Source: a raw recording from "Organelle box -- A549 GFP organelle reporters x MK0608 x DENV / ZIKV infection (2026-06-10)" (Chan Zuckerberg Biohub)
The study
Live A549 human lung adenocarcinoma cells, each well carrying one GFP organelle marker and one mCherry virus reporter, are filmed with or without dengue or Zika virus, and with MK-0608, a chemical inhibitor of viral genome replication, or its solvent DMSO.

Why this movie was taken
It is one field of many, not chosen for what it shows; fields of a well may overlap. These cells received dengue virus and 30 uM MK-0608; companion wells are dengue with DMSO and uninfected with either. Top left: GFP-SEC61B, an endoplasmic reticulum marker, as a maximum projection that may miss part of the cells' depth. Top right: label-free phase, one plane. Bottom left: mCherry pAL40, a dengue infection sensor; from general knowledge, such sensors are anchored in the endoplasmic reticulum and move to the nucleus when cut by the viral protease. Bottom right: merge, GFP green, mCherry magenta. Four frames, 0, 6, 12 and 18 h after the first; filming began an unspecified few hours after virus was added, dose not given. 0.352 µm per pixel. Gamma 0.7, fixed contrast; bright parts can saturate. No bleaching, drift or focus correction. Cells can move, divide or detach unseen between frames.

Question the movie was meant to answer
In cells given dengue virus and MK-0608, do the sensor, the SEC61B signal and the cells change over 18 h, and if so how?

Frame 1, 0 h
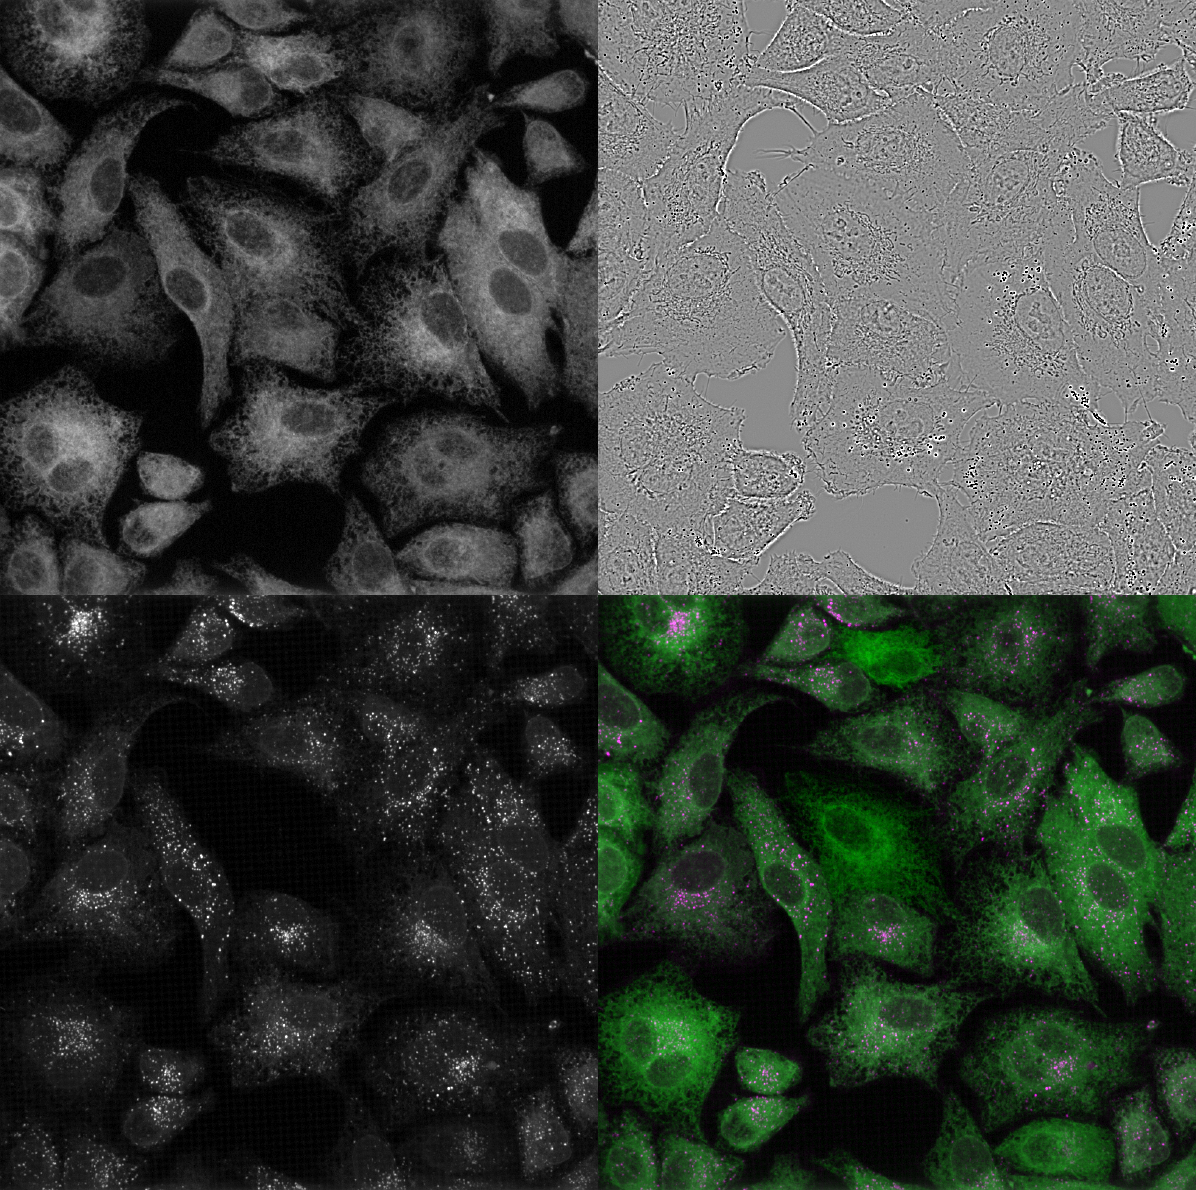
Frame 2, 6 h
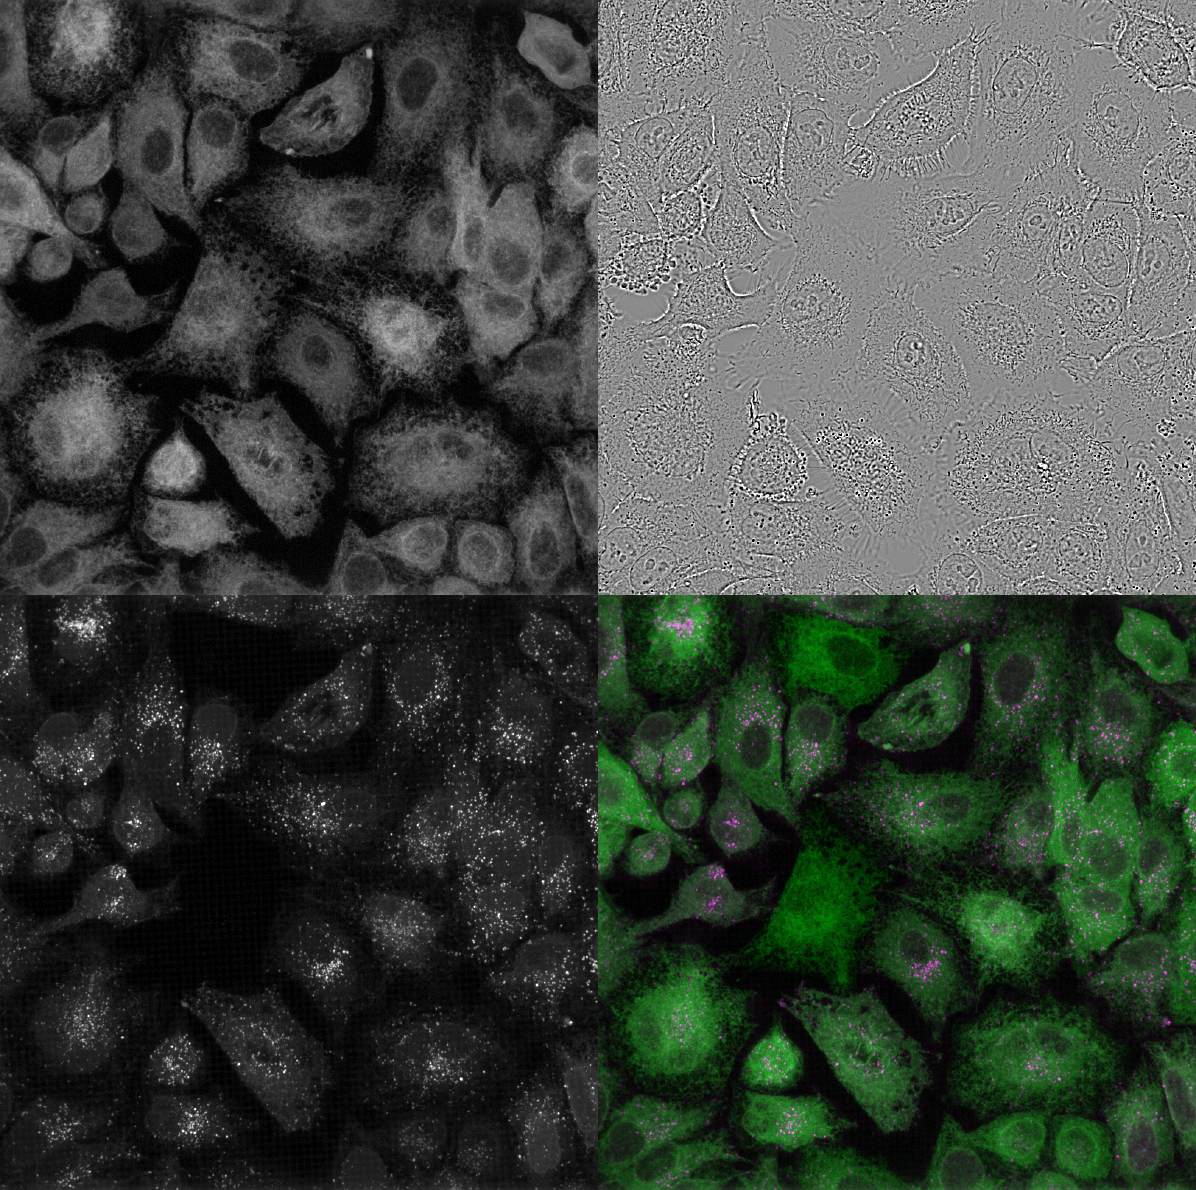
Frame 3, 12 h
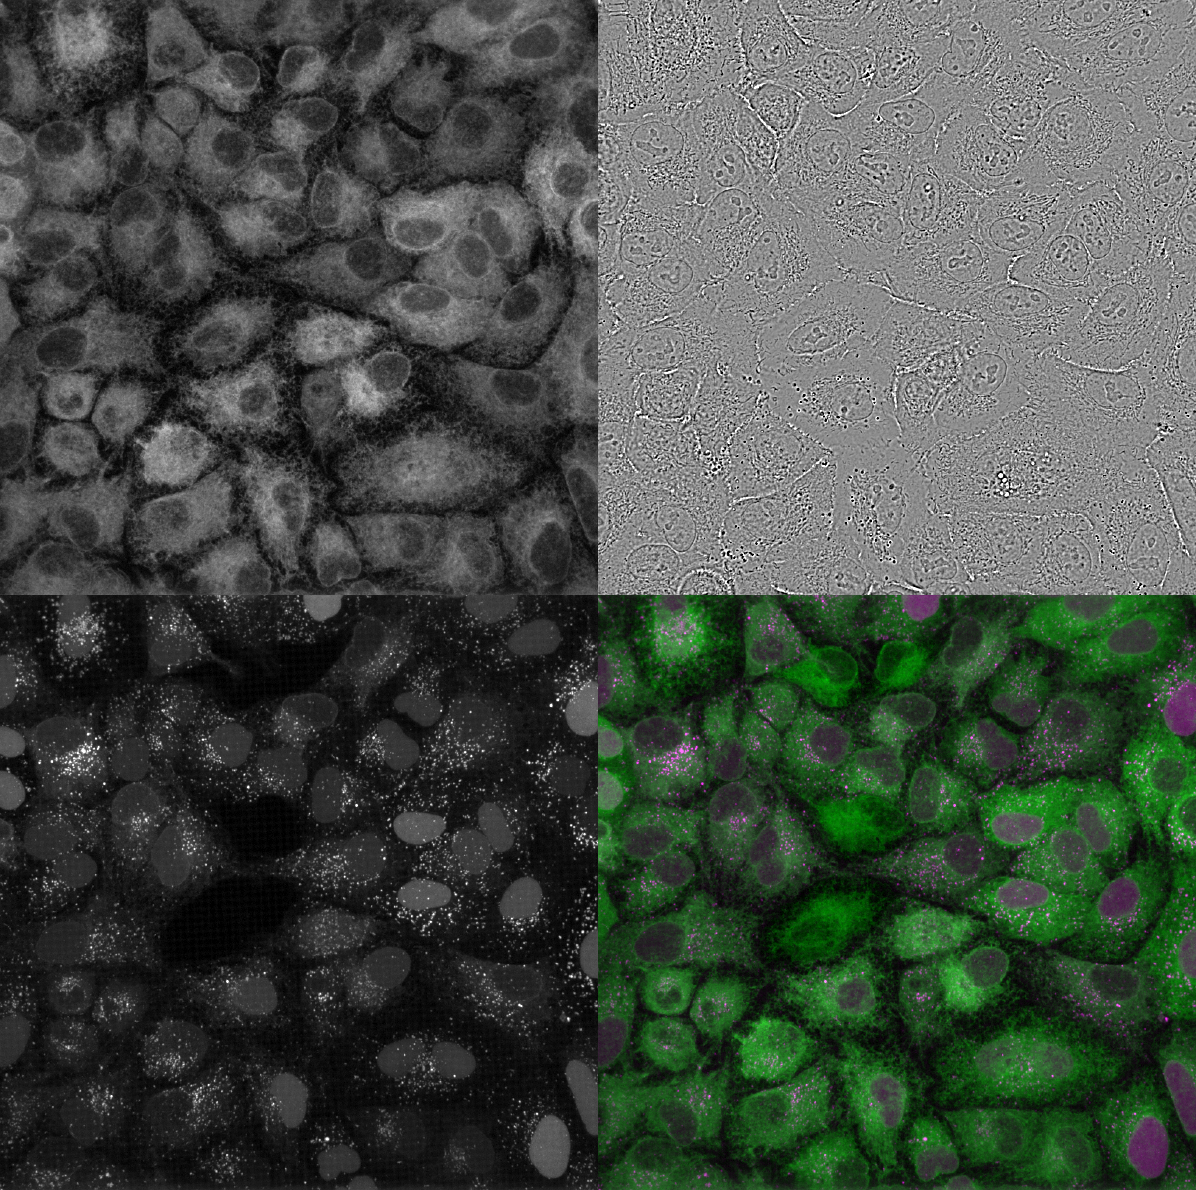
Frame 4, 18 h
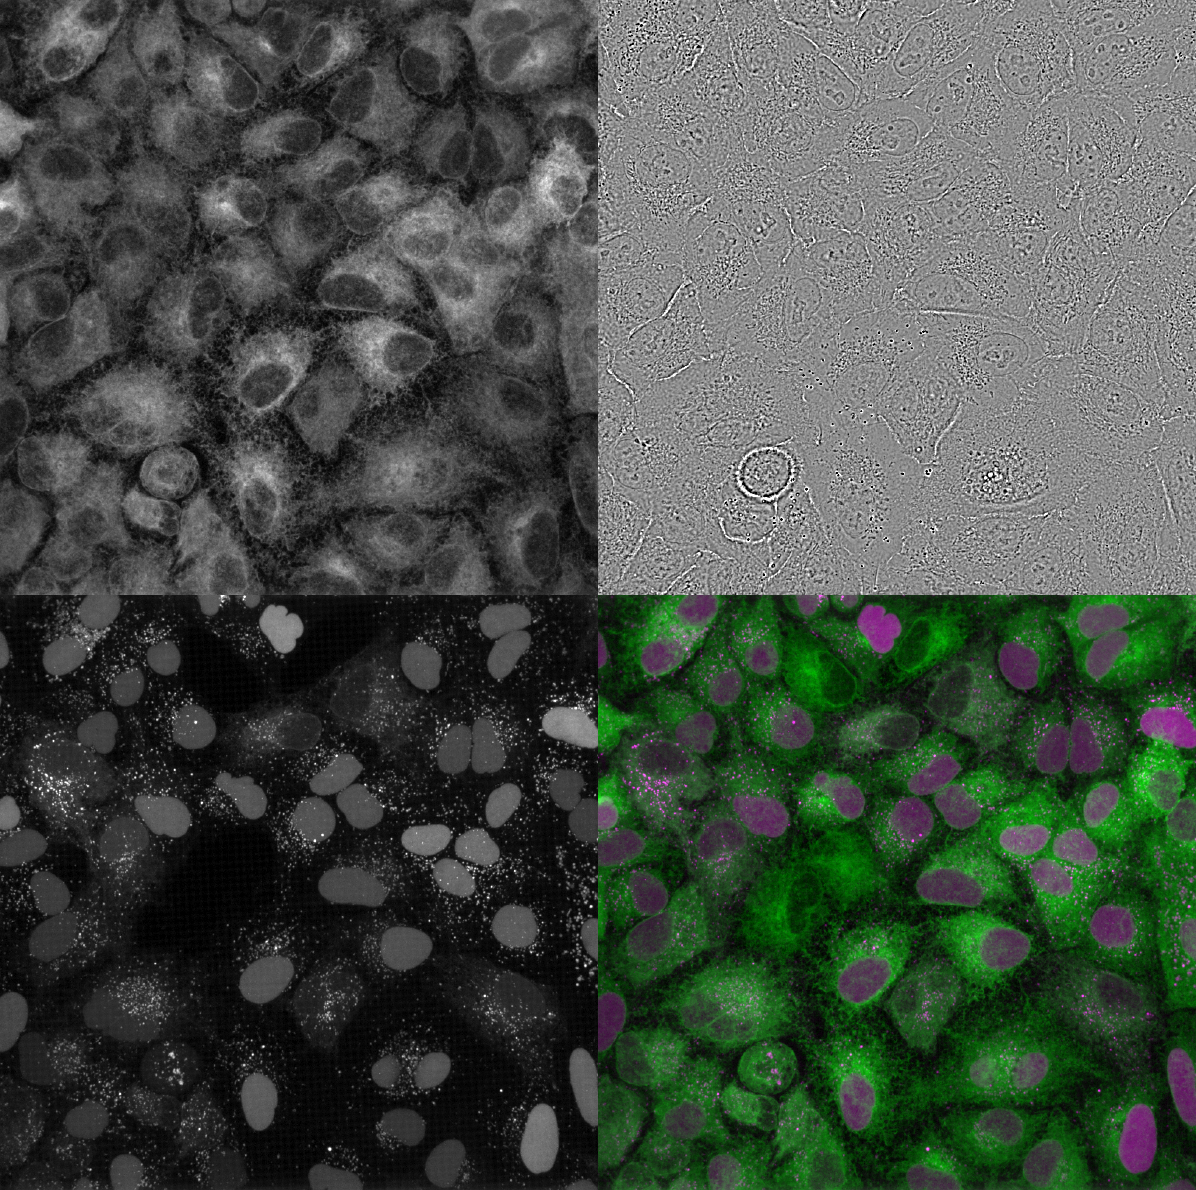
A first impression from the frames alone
Dengue sensor cleavage breaks through 30 uM MK-0608 after a delay. Almost no nucleus is filled at 0 or 6 h, then mCherry fills many nuclei to very different levels by 12 h and most sensor-positive nuclei by 18 h. By the notes, uninfected wells never fill, and a DMSO dengue field runs about 6 h earlier. A polymerase inhibitor should keep protease low, so the late rise suggests slowed rather than blocked replication. Alternatives are a saturating virus dose with translation of incoming genomes, or a sensor that needs little protease. The continued rise after 12 h favours some ongoing replication but does not prove it.

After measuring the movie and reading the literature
Antiviral well: dengue sensor switches later, not never
In one well given dengue virus plus the replication blocker MK-0608, a red sensor that moves to the nucleus when the viral protease cuts it still filled about 50 of 56 hand-marked nuclei in the main field by 18 hours, some 4 to 7.5 hours later than in the one solvent-treated well; why it fills at all was not tested.

The decisive tests (viral RNA, NS3, dose series, polymerase-dead genome) are not in these data. What follows is what the pictures show, with cause left open.

A red sensor, by general knowledge held on the endoplasmic reticulum until the dengue protease cuts it, should stay out of nuclei if infection is stopped. In the main field, given dengue virus and 30 uM MK-0608, strongly filled nuclei number 1, 1, 27 and 43 at 0, 6, 12 and 18 h (seen). Of 56 hand-marked nuclei at 18 h, 50 are filled by the ratio test. The second treated field, same well, gives 0, 1, 24 and 41. Two solvent fields give 0, 23, 47, 50 and 0, 12, 50, 60. Two uninfected fields, one with drug and one without, give zero in all eight frames. Filling therefore goes with virus, and the treated well lags by about 4-5 h at 12 h and 5-7.5 h at 18 h. This compares one well with one well.

The likeliest cause is partly inhibited replication (inference, about 0.5). By 6 h only 5-8% of the eventual nuclear rise had occurred, interval up to 18%. This rejects constant protease, but not a protease pool steadily accumulating from incoming genomes, which I estimate would give 11-18%. Weak filling may have begun by 6 h: 6 of 21 hand-marked nuclei pass the ratio test, against 2 of 20 at 0 h. Late drug addition or a well difference is also possible, since the record states no dose or drug timing.

Published results cut both ways. EC50 values of 5-15 uM are quoted for several flaviviruses, but in Vero cells 11 uM almost completely blocked Zika antigen, and the drug is reported active on dengue in A549. Near-universal sensor filling at 30 uM is thus more than simple potency figures predict, but dose and cell differ. The nearest opened paper, PMC9640912, shows the same kind of sensor turning on from about 8 h after dengue infection without this drug. What remains new is only the time course under MK-0608.

Could processing produce it? The mCherry panel is reduced in size, with gamma and fixed contrast; its z-handling is not stated. A projection could lay cytoplasmic signal over a nucleus, but not create sharp, uniform nuclei only in infected wells while cytoplasmic haze fades. The 6 h spacing limits onset timing. Fields were not chosen at random by me.

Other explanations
1. Protease translated from incoming genomes, accumulating and cutting slowly. FOR: nearly all cells respond (50 of 56), so dose is probably high; the sensor integrates irreversibly; strong published inhibition at lower doses in other systems; 6 h data do not reject steady accumulation. AGAINST: constant protease rejected; a polymerase-dead WNV replicon gave over 90% less GFP, a different readout. About 0.25.
2. Drug added late, or weakly activated or lost, so replication runs first or resumes. Not separable here; overlaps with incomplete inhibition. About 0.2 as a separate cause.
3. Well difference in dose, timing or health with no drug effect on timing. FOR: one well per arm. AGAINST: both fields per well agree, direction expected. About 0.25 for the lag; it would leave the filling as ordinary infection.
4. Resistant virus. Below 0.02: too fast and in too many cells.
5. Sensor leak, mitosis, drug toxicity. Disfavoured: 0 filled nuclei in 8 uninfected frames, although only one field per arm and denser at the start.
6. Display or projection artefact. Disfavoured: see full report.

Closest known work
Nearest: PMC9640912 (opened, passages). ER-anchored NLS protease sensor in DENV-infected U2OS cells: nuclear from about 8 h, half-maximum about 14 h, cleavage tracks NS3 and MOI, none in mock. Same: sensor principle, virus dependence. Differs: no MK-0608 in passages read. Left as new: only the time course of such a sensor under MK-0608.
PMC4862633 (opened, passages): 7DMA (MK-0608) against Zika in Vero. Quotes EC50 5-15 uM for several flaviviruses, but 11 uM almost completely blocked antigen, 22 uM lowered RNA 1.7 log10, 45 uM or more 3.9 log10. Delays disease in mice. Differs: virus, cells, no protease sensor.
PMC12928577 (opened, passages): MK-0608 active on DENV2 in A549, antigen at 24 h; S1 dose curve not seen; polymerase-dead replicon loses over 90% of GFP-expressing cells. Differs: endpoint.
PMC12057363 (opened, passages): related fluoro analogue, not MK-0608.
PMC11271582 (opened, passages): NS4B inhibitor.
PMC5697845 (abstract opening only): another NS3-driven nuclear reporter.

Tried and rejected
Opened-intensity percentiles: puncta and bright ER contaminate; uninfected fields also have 7.7% or less of area above 100. GFP-hole segmentation: misses crowded nuclei, accepts gaps. Contrast-only counts: 8-23 false objects in uninfected frames. Texture limit set after seeing these, so not blind. Tracking 12 to 18 h matched only 4 and 8 nuclei (median rise 1.47 and 1.67 times, one of the 12 falling to 0.77): too few. Floor-free hand seeding rejected a constant-protease model but not accumulating input-derived protease; my first argument for replication was too strong. My first statement that 30 uM is 'only 2-6 times EC50, so residual replication is expected' was also weakened by a check.

